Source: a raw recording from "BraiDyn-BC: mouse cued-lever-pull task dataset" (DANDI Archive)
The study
Wide-field calcium imaging of the dorsal cortex in mice trained over 15 sessions to pull a lever with the right forelimb within 1 s of a tone and hold it for water, with behavioural recording.

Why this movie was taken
One of many recordings, not chosen for its content. Awake, head-fixed, water-restricted female VG1-GC#66 (VGluT1-Cre::Ai162, 134 days old), training day 1. GCaMP6s in excitatory neurons, imaged through the intact skull, reports population calcium activity, not single cells. Olfactory bulbs at top, visual cortex at bottom, left hemisphere on the left. Left panel: blue-excited fluorescence, fixed contrast, motion-corrected. Right panel: blue dF/F minus violet dF/F (reduces blood-flow signals; some remain on vessels) against each pixel's 25th percentile in the clip, -5.7% black to +31.8% white; brighter = more active. 199 frames, 9 raw frames averaged each (about 0.3 s), 0-59.4 s, so faster events are blurred. No scale. No bleaching correction. Tones (0.2 s) at 3.8, 45.5, 50.6 and 55.5 s, all missed, no water. Lever-pull bouts occur between 6.3 and 46.7 s, licks between 5.5 and 56.2 s; load-sensor movement is highest at 36-40 s (2.5 times session average).

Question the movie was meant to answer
Where and when does cortical activity change, and does it relate to tones, lever pulls, licking or body movement?

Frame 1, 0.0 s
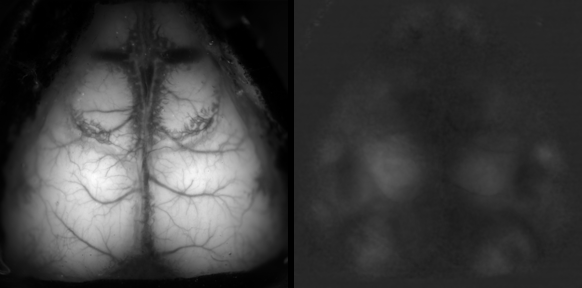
The dorsal cortex of an awake mouse is filmed through intact skull, with the frontal motor areas behind the olfactory bulbs, somatosensory cortex further back and to the sides, and visual cortex at the rear. Excitatory neurons carry GCaMP6s, which brightens when spiking and synaptic input raise calcium; each pixel pools many cell bodies and much neuropil, and the sensor's slow decay outlasts the spikes. Surface vessels and the midline sinus absorb light, so raw brightness maps expression and optics more than activity. Thalamic input drives the sensory areas, while callosal and other long-range connections tend to keep the hemispheres in step. On this first training day the mouse has probably not yet linked tone, right forelimb pull and water, so the question is whether activity follows sound, limb, tongue or general movement.

Before any tone or recorded pull, the cortex is mostly near its low baseline, but not silent. Paired central patches, probably limb and trunk somatosensory cortex, are modestly active, the left more than the right. Weaker activity marks both visual areas and a lateral spot on the right, probably face-related or secondary somatosensory cortex. With no task event yet, this could be spontaneous activity, small posture or whisker movements, or the decaying tail of an earlier event; one frame cannot separate them.

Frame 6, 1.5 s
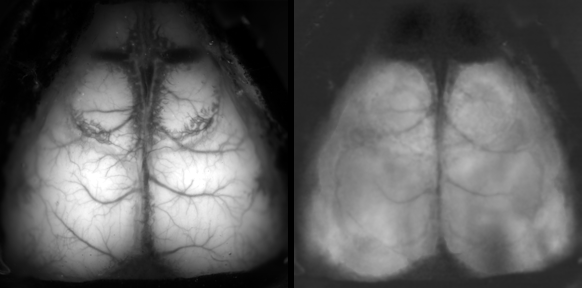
The cortex switches from near-quiet to broad activation within about 0.6 s. The central somatosensory and visual patches first fade almost to baseline by 0.9 s, so they were a short-lived episode or the tail of one. At 1.2 s excitatory populations at the back of both hemispheres then light up strongly, across much of left visual cortex but mainly its lateral part on the right. By 1.5 s activity fills frontal, somatosensory and posterior cortex on both sides, while the posterior peaks weaken and right medial visual cortex stays low. The olfactory bulbs dim, arguing against a uniform lighting change.

This comes over 2 s before the first tone and before any recorded pull or lick, so none of these triggered it. Load-sensor movement is slightly below the session average, so a large body movement is unlikely, and the fine skull-edge shift at 1.2 s is probably image alignment responding to the posterior brightening. A spontaneous wave spreading forward fits the order; arousal, a whisker or eye movement, or an unrecorded visual stimulus remains possible. In other awake mice, largely bilateral fluctuations occur without stimuli or overt behaviour (PMC6510533).

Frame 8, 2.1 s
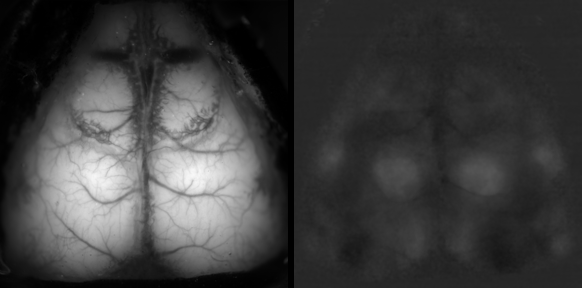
The cortex-wide activation ends almost as fast as it began: frontal and posterior excitatory populations fall most of the way by 1.8 s and sit near baseline by 2.1 s. GCaMP6s decays slowly, so firing probably stopped early, in a brief burst; blood-volume changes left by the subtraction could steepen the fall.

The decline is uneven. The paired central patches, probably limb and trunk somatosensory cortex, also dim, but less than their surroundings, so they emerge as islands together with a small lateral spot on each side, probably secondary somatosensory or face-related cortex. Similar sites were active at the start, though the right central patch now slightly exceeds the left. This recurring, bilateral pattern fits lingering touch or posture feedback after a movement, or a favoured spontaneous state. Lateral left and medial right visual cortex dip slightly below baseline, through reduced firing or delayed blood flow. The first tone is still 1.7 s away, so the whole episode is task-independent.

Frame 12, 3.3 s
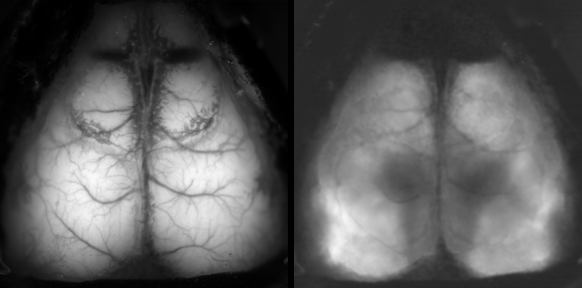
The cortex drops into a quiet trough, then starts a second cortex-wide activation on its own. By 2.4 s the limb and trunk somatosensory patches have almost faded, and by 2.7 s excitatory populations sit slightly below baseline almost everywhere, lowest in lateral posterior cortex. This fits a pause in shared synaptic drive, though leftover blood-volume change could deepen it.

By 3.0 s frontal and posterior populations of both hemispheres rise together, and by 3.3 s they are far brighter, strongest in posterior-lateral cortex, probably lateral visual and neighbouring association areas. The central patches lag: near baseline at 3.0 s, only moderately raised at 3.3 s. Midline posterior cortex, probably retrosplenial, is also weaker. So limb and trunk cortex does not simply follow the global signal, which weakens limb feedback as the cause here.

The tone comes only at 3.8 s, so it cannot be the trigger. Recurrence about 1.8 s after the first event suggests slow spontaneous or arousal fluctuations; repeated face or whisker movement remains possible.

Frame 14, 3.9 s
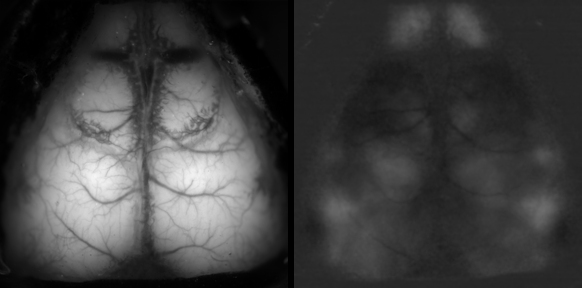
The second cortex-wide activation collapses within about 0.6 s, like the first. Frontal and posterior excitatory populations dim sharply by 3.6 s, while the left limb and trunk somatosensory patch brightens slightly and overtakes its surroundings. Both central patches remain as faint islands at 3.9 s, when frontal cortex is slightly below baseline. Their late peak supports the earlier lag: limb and trunk cortex follows the global wave, perhaps through delayed touch or posture feedback, or spread within cortex.

The olfactory bulbs brighten at 3.6 s and more at 3.9 s as cortex falls. Mitral and tufted cells, probably labelled here, may be driven by a sniffing bout; residual blood-flow signal is another possibility.

The tone at 3.8 s coincides with paired posterior-lateral spots, perhaps bordering auditory cortex. These sites were already bright at 3.3 s and are fading, so they give no clear evidence of a tone response, although decay of the earlier event could mask a small one.

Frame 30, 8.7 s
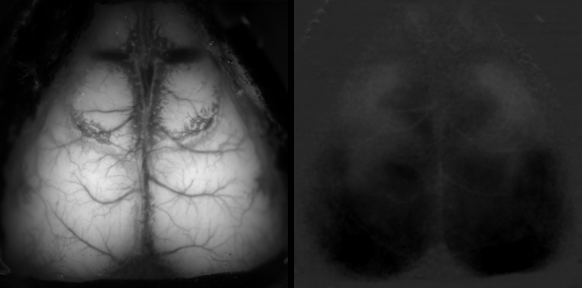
Excitatory cortex falls into a deep trough after the missed tone, then re-engages as the mouse licks and pulls. At 4.8 s nearly the whole cortex is below baseline, probably reduced shared drive exaggerated by delayed blood volume, with no clear tone-evoked activation. It returns near baseline by 5.4 s.

Both limb and trunk somatosensory patches rise from 5.7 s, during the first licks, so they are active before the lever moves; posture and licking probably contribute. Once pulling starts at 6.3 s, their lateral part, probably forelimb cortex, becomes clearly left-dominant (about 16% against 11% at 6.6 s, 15% against 8% at 6.9 s), as touch and position feedback from the right forelimb should produce. The patches fade to baseline by 7.8 s, as the bout ends. Limb cortex now leads, so its earlier lag is not a fixed rule.

At 7.2 s, with pulling already under way, activity surges briefly in visual and lateral posterior cortex, sparing midline retrosplenial cortex; arousal or self-generated visual input could explain it. It largely collapses by 7.8 s. At 8.7 s posterior cortex is suppressed while anterolateral frontal cortex is faintly raised on both sides, perhaps orofacial or motor activity.

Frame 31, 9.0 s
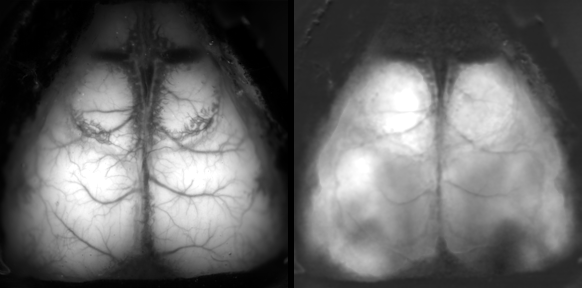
Excitatory populations across both hemispheres switch from the trough to strong activation within one 0.3 s step, the brightest burst so far, as the right forelimb pulls the lever: a short pull bout is recorded at 9.0-9.3 s. The burst favours the left hemisphere, opposite the pulling limb. Medial frontal (motor) cortex reaches about 31% on the left and 25% on the right, the limb patches about 23% and 18%, and a lateral parietal patch, probably barrel cortex, about 28% and 17%. Contralateral motor command and limb feedback explain this bias well, and right-sided whisker movement or contact may add the barrel peak.

The strong activity on the other side shows that one limb's control is not the whole event; arousal, postural support or callosal spread probably adds the shared part. Averaging hides whether the burst preceded the lever movement or followed it, and an abrupt cortex-wide discharge could itself jerk the limb. Right medial visual cortex again barely joins, so shared drive does not reach all areas equally. The tone ended about 5 s earlier, making it an unlikely trigger.

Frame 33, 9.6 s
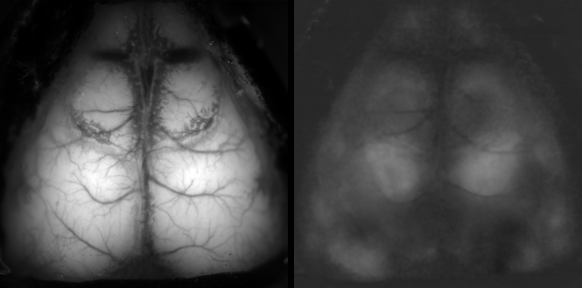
The third cortex-wide burst shuts down within about 0.6 s as the short pull ends, leaving limb and trunk somatosensory cortex as the most active region. Left medial frontal cortex falls from about 31% to 5% and the left barrel-like patch from 28% to 6%, and most of the left bias is gone by 9.6 s. The command or movement that drove it was probably a brief volley.

The limb and trunk patches also decline, but only to about half, so by 9.6 s they stand out on both sides at about 11%. Their excitatory cells probably still receive input, such as touch and posture feedback after the pull, while shared drive withdraws elsewhere. In the lateral, forelimb part of the patch the left lead shrinks from about 8% to zero over the same 0.6 s, so the pull-related component is short and what lingers is bilateral. A similar sequence followed the two pre-tone bursts, when no pull was recorded, so the lingering part need not reflect the lever.

Left posterior-lateral visual cortex fades more slowly than frontal cortex. The olfactory bulbs brighten faintly as cortex falls, as at 3.9 s, from sniffing or residual blood-flow signal.

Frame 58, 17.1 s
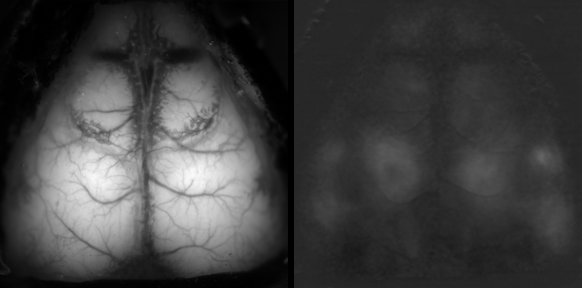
Rather than switching on as a whole, excitatory cortex now passes through brief, regional states, and its strongest events are two visual surges. By 10.8 s frontal and lateral cortex are below baseline while midline posterior cortex, probably retrosplenial, and small lateral visual spots stay raised, so retrosplenial cortex can be active when other areas are quiet. Visual cortex saturates on both sides at 12.3 s, lingers longer on the left, falls into a trough by 13.5 s, and surges again at 16.2 s (about 25%), with limb cortex near baseline both times. Load-sensor movement is less than half the session average in both windows, so large body movement is an unlikely cause; arousal, eye movement or spontaneous network switching fits better.

Short pulls at 11.1, 12.1 and 14.2 s recruit limb cortex little. Around the 14.2 s pull anterolateral frontal bands, probably orofacial or forelimb motor cortex, rise on both sides, already starting at 13.8 s, so they may carry preparation. At 16.8-17.1 s, around another pull, the limb patches re-emerge on both sides with a focal right lateral spot, probably secondary somatosensory or face-related cortex. Right medial visual cortex is suppressed at 13.2 and 14.7 s but joins strongly at 16.2 s, so its weak participation was not a fixed limit. No tone occurs here.

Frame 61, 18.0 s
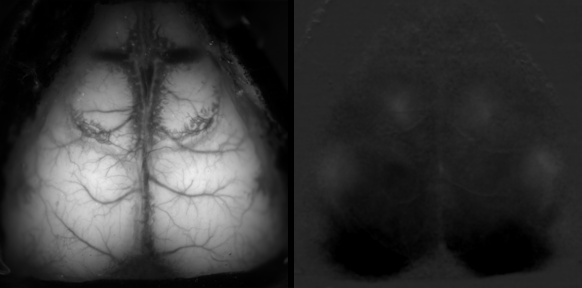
Activity in excitatory cortex shifts forward and to the sides while visual cortex on both sides drops to the bottom of the display, so its true depth is hidden. The limb and trunk somatosensory patches fade within about 0.6 s, the left ending slightly darker than its surroundings. The short pull bout ends at 17.1 s, so their input probably stopped with it. Visual populations sink progressively, reaching this floor less than 2 s after their surge at 16.2 s. Firing has probably fallen there, but delayed blood-volume increase may deepen the dip: nearby vessels now stand out faintly, a sign of imperfect correction.

By 18.0 s, small frontal spots, probably motor cortex, emerge in both hemispheres, sharper on the left, while lateral sites persist weakly on both sides. They are only about 1% above baseline and stand out mainly because their surroundings are lower. Together they could be motor and face-related sensory cortex engaged by whisker, mouth or limb movement, though this is a guess. The olfactory bulbs brighten briefly at 17.4 s, before the frontal spots, which would fit a sniff. No tone occurs here.

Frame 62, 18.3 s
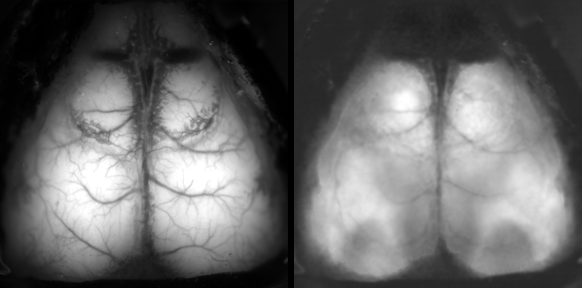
Excitatory populations across both hemispheres fire into another cortex-wide burst within one 0.3 s step, just as a new pull bout begins at 18.3 s. Raw fluorescence rises by about 25% in motor cortex too, which supports a real calcium rise. The faint frontal spots at 18.0 s mark where activity now peaks: medial frontal (motor) cortex reaches about 28% on the left and 25% on the right, a bias expected if left motor cortex commands the right forelimb. The weakly active lateral sites grow into broad parietal bands on both sides, probably including barrel and face-related cortex. Because frontal and lateral foci appear one step earlier, movement preparation may have begun before the lever moved, though averaging hides the exact order.

This is the second abrupt burst to coincide with a pull onset, after 9.0 s, so a movement-linked origin gains support. Limb and trunk cortex rises strongly (about 22%) but almost equally on both sides, so it carries more than right-limb feedback, and retrosplenial cortex rises less. Central visual cortex climbs from its trough but stays a dimmer island on each side, through weaker drive or leftover blood volume. The last tone was over 14 s earlier.

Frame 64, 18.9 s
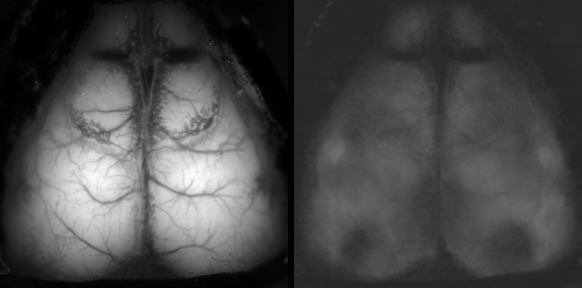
The cortex-wide burst loses about two-thirds of its signal within 0.6 s although the pull bout continues to 20.1 s, so it marks the start of the action rather than the time the lever is worked. Excitatory firing probably stopped almost as soon as it peaked. Left medial frontal (motor) cortex falls to about a quarter of its peak; by 18.6 s it is still a recognisable focus, and by 18.9 s it nearly merges with its surroundings. Retrosplenial cortex declines in step with the rest.

The limb and trunk somatosensory patches fade slightly less steeply, so they faintly outlast motor cortex on both sides, as after earlier bursts. The small lateral spots, probably secondary somatosensory or face-related cortex, keep almost half of their peak and now stand out most. They had no clear lead during the burst, so they are probably retaining input, perhaps touch feedback, rather than newly activating. Central visual cortex falls to about 3%, still the dimmest part of posterior cortex.

The olfactory bulbs, near baseline during the burst, brighten again as cortex falls. This recurrence could mean sniffing follows each episode, but a shared blood-flow residue is equally plausible and weakens my reading of the 17.4 s brightening as a sniff leading the frontal activity.

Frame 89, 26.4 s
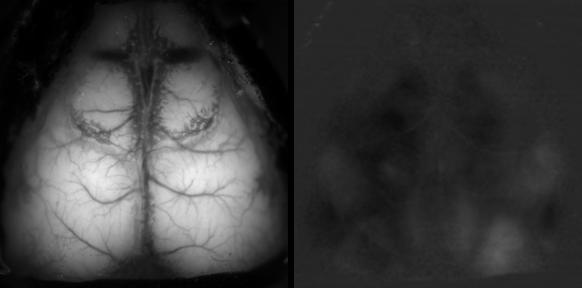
Excitatory cortex moves from the pull bout through two visual surges into another pull-linked, cortex-wide burst, then falls silent. Visual cortex saturates on both sides at 19.5 s, and by 20.1 s, as pulling ends, limb and trunk somatosensory cortex is strongly active, the right patch more (about 16% against 13%), while frontal cortex stays low. Touch and posture feedback from the whole body fits this better than right-forelimb use alone. The olfactory bulbs brighten at the same time, so their signal is not simply the inverse of cortical activity.

By 21.3 s posterior cortex is deeply suppressed but paired frontal spots persist. A second visual surge at 21.9 s (about 24%) comes with low load-sensor movement, favouring arousal, eye movement or spontaneous drive over body movement.

At 23.7 s left visual cortex leads, and at 24.0 s, as a pull begins, the whole cortex is active, peaking in medial frontal (motor) cortex, about 22% left and 19% right. This third coincidence of a left-leaning motor peak with pull onset strengthens the link to right-forelimb action; the weak barrel-like peak argues against whisker drive as the common cause. Frontal and somatosensory cortex are far below baseline by 25.2 s, perhaps exaggerated by delayed blood volume. By 26.4 s right visual cortex alone is moderately raised. No tone occurs here.

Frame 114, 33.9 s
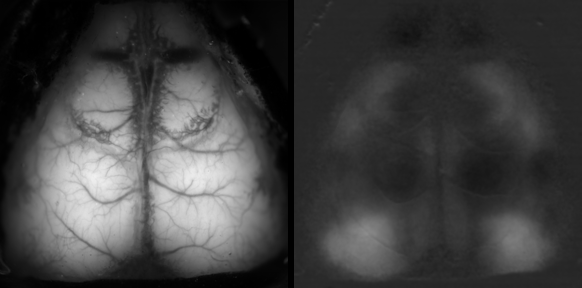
Excitatory cortex alternates twice between a state with limb and trunk somatosensory cortex engaged and one with it quiet, and both engaged states accompany pulling and licking. At 27.6 s, within a pull bout (26.9-28.5 s) that opens with licking, both limb patches, visual cortex and the olfactory bulbs are active while retrosplenial cortex stays low; load-sensor movement is above average. The limb patches fade from 28.2 s, largely gone as the bout ends. At 30.0 s limb cortex is near baseline with dark cores and left visual cortex is low, while medial frontal cortex and a left barrel-like patch are slightly raised.

Licking resumes at 30.4 s and pulling at 30.9 s, and the limb patches return by 31.2 s, peak at 32.1 s and weaken by 32.7 s. Unlike at 6.3-7.2 s they are nearly symmetric, so they probably carry feedback from posture and mouth as well as the pulling limb. By 33.9 s they are dark, and both visual areas and anterolateral frontal bands, probably orofacial motor and sensory cortex, take over.

The bulbs brighten with the limb patches, so my link between bulb brightening and falling cortex was too narrow. Sniffing during body adjustment is plausible, though shared blood flow could contribute. Visual cortex joins either state, so it does not simply oppose limb cortex. No tone occurs here.

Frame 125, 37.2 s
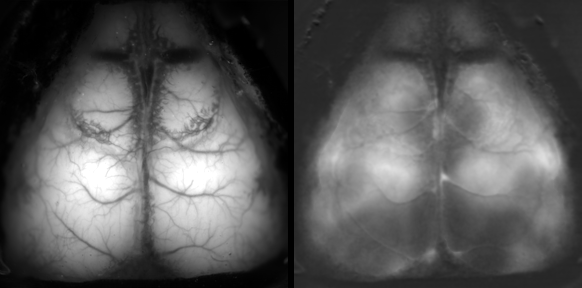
Excitatory activity passes from visual cortex to most of the hemisphere, collapses, then rebuilds around limb and trunk somatosensory cortex as the mouse enters its strongest body movement. Both visual areas surge at 34.2 s, and by 34.5 s the right reaches the top of the scale as the left fades, while the limb patches stay low. Load-sensor movement is only 0.2 of the session average from 34 to 36 s, so body movement does not explain this surge; an eye movement, a change in arousal or spontaneous drive could. By 35.1 s visual cortex has dropped and frontal and parietal populations are moderately active, so the peak shifts forward, by spread or by separate inputs. Nearly the whole cortex is below baseline at 36.0 s, retrosplenial cortex and a left lateral spot least so.

Limb cortex begins to rise at 36.3 s, just after a pull bout and continuous licking start at 36.1 s, and with lateral sites and frontal spots it strengthens to 37.2 s, while visual and retrosplenial cortex lag. Load-sensor movement jumps to 2.5 times average over the same period, so the bilateral limb pattern is best read as touch and posture feedback from pulling, licking and the whole body together. The midline sinus and its veins now shine, a blood-flow or motion residue, but limb cortex also brightens in raw fluorescence, supporting a real calcium rise. No tone occurs here.

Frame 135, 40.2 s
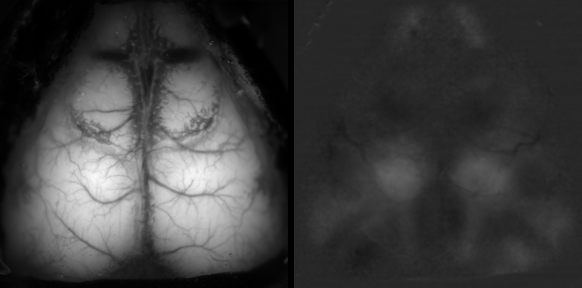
The limb and trunk somatosensory cortex of both hemispheres stays engaged for more than 2 s, unlike the brief bursts before, then disengages as licking, pulling and the strongest body movement end. Its excitatory cells peak at 37.5 s (about 24% left, 19% right), dip to about 19% by 38.4 s, and peak again at 39.0 s, during a second pull bout (38.2-39.1 s). They remain high through 39.3 s and fade sharply by 40.2 s. Licking runs to 38.6 s and load-sensor movement is high throughout 36-40 s, so the two-sided pattern fits combined feedback from limbs, mouth and posture; the small left lead could be the right forelimb's share. Arousal may contribute.

Other areas follow different courses. Frontal cortex, still active at 38.7 s, falls first and is near baseline by 39.6 s, perhaps as motor drive ends while feedback and slow GCaMP6s decay linger in limb cortex. Retrosplenial and medial visual cortex stay comparatively low, but a right posterior-lateral visual spot strengthens until 39.3 s. The olfactory bulbs brighten, dip at 38.7 s and brighten again, compatible with sniffing; the sinus shine returns during that dip, so blood flow or motion could contribute. No tone occurs here.

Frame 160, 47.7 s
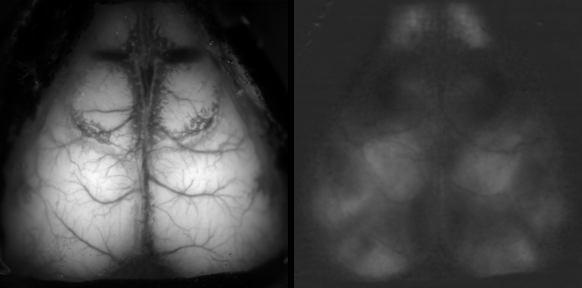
Excitatory cortex swings from the limb and trunk somatosensory state to a visual state and back. After a pull begins at 41.1 s, with licking, limb cortex strengthens to a peak at 42.0 s, and its forelimb part leads on the left (about 19% against 13% at 41.7 s), as right-forelimb feedback should. The lateral sites and olfactory bulbs rise too, the bulbs slightly later. At 43.8 s visual cortex saturates on both sides while the limb patches stay low and the bulbs dim. No pull, lick or tone occurs then, and load-sensor movement is near average, so arousal, eye movement or spontaneous drive is more plausible than body movement.

Posterior activity is low before the 45.5 s tone. Frontal and limb cortex start to rise in the 0.3 s frame that straddles it, and licking begins at 45.6 s, so a sound response cannot be separated from licking; no auditory-side focus exceeds its surroundings. By 46.2 s both limb patches are strong, the right more (about 20% against 16%), before any pull, so posture or mouth feedback drives this phase. After the momentary pull at 46.7 s the forelimb part turns left-dominant (21% against 16% at 47.1 s), again the side expected from the right limb. By 47.7 s limb cortex weakens and frontal cortex is near baseline, while the bulbs stay bright, perhaps with continued sniffing.

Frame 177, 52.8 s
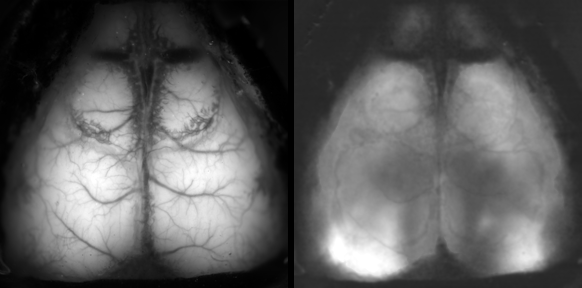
Excitatory cortex leaves the limb and trunk somatosensory state, then enters a visual surge and a frontal-led cortex-wide burst. The limb patches and lateral sites strengthen together to 48.9 s, decline from 49.5 s and nearly vanish by 50.4 s. No pull is recorded after 46.7 s, but load-sensor movement is 1.8 times average at 48-50 s, so this limb activity fits posture and touch feedback rather than lever work.

The 50.6 s tone is followed within one frame, at 50.7 s, by a strong surge of visual cortex on both sides (about 24%). Its rise is already visible in the 50.4 s frame, mostly before the sound, and near-identical surges came without tones at 34.2 and 43.8 s, so coincidence is as likely as a tone-triggered arousal response. Posterior-lateral cortex rises little more than its surroundings, so no auditory focus is evident.

Limb and lateral areas are at or below baseline by 51.6 s. At 52.5 s frontal and anterolateral cortex of both hemispheres activates first (about 18%) while visual and limb cortex are still near baseline; at 52.8 s lateral visual cortex saturates, more extensively on the left. A lick is recorded at 52.8 s, so the frontal lead could be orofacial motor preparation, though no pull occurs. The olfactory bulbs brighten at 51.9 s without the limb patches, so my pairing of the two was too strict.

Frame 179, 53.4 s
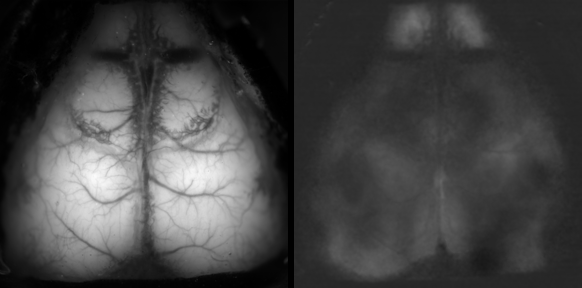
The cortex-wide burst shuts off within about 0.6 s, leaving limb and trunk somatosensory cortex faintly engaged. Lateral visual populations lose about half of their signal by 53.1 s and only traces remain at 53.4 s, while frontal cortex falls to about 2%. Shared excitatory drive has probably been withdrawn, with delayed blood volume perhaps steepening the fall.

The core of the left limb patch, a dim island during the burst, brightens slightly by 53.1 s as the left barrel-like area beside it halves, then fades more slowly than its surroundings. A weaker focus persists on the right, toward the side. This repeats the late limb peak at 3.6 s and suggests touch or posture feedback arriving after the burst. Retrosplenial cortex also outlasts frontal cortex, unlike at 18.9 s.

The olfactory bulbs brighten steadily as cortex dims, so they follow their own input, plausibly sniffing, although residual blood-flow signal remains possible. No tone occurs here.

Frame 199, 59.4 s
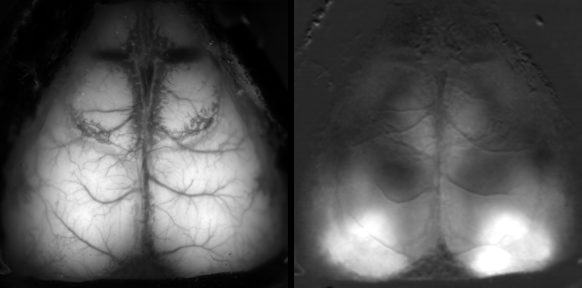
Excitatory cortex runs from a deep trough through a retrosplenial and then a brief limb state to a visual surge that ends the clip. By 54.3 s lateral and visual populations reach the bottom of the scale, about 1.5 s after their burst, probably through reduced firing plus delayed blood volume. Retrosplenial cortex then leads on its own, at about 8-12% from 54.6 to 55.8 s, while load-sensor movement is at its lowest of the clip, so it can be active when the body is still. This began about 1 s before the 55.5 s tone, which adds no clear auditory focus.

Licking resumes at 55.6 s, and limb patches rise to about 10% by 56.1-56.4 s, with the olfactory bulbs slightly later, before both fade by 57.3 s. Licking and posture explain this at least as well as sound.

By 59.4 s both visual areas saturate and the midline frontal strip rises moderately, while limb patches and bulbs are low. Load-sensor movement is again low and no pull, lick or tone occurs, so body movement is a poor explanation; an unmonitored eye movement, arousal or spontaneous drive remains. Overall, limb cortex tracks body movement and licking, three of the six abrupt bursts mark pull onsets, and visual surges track no recorded event.

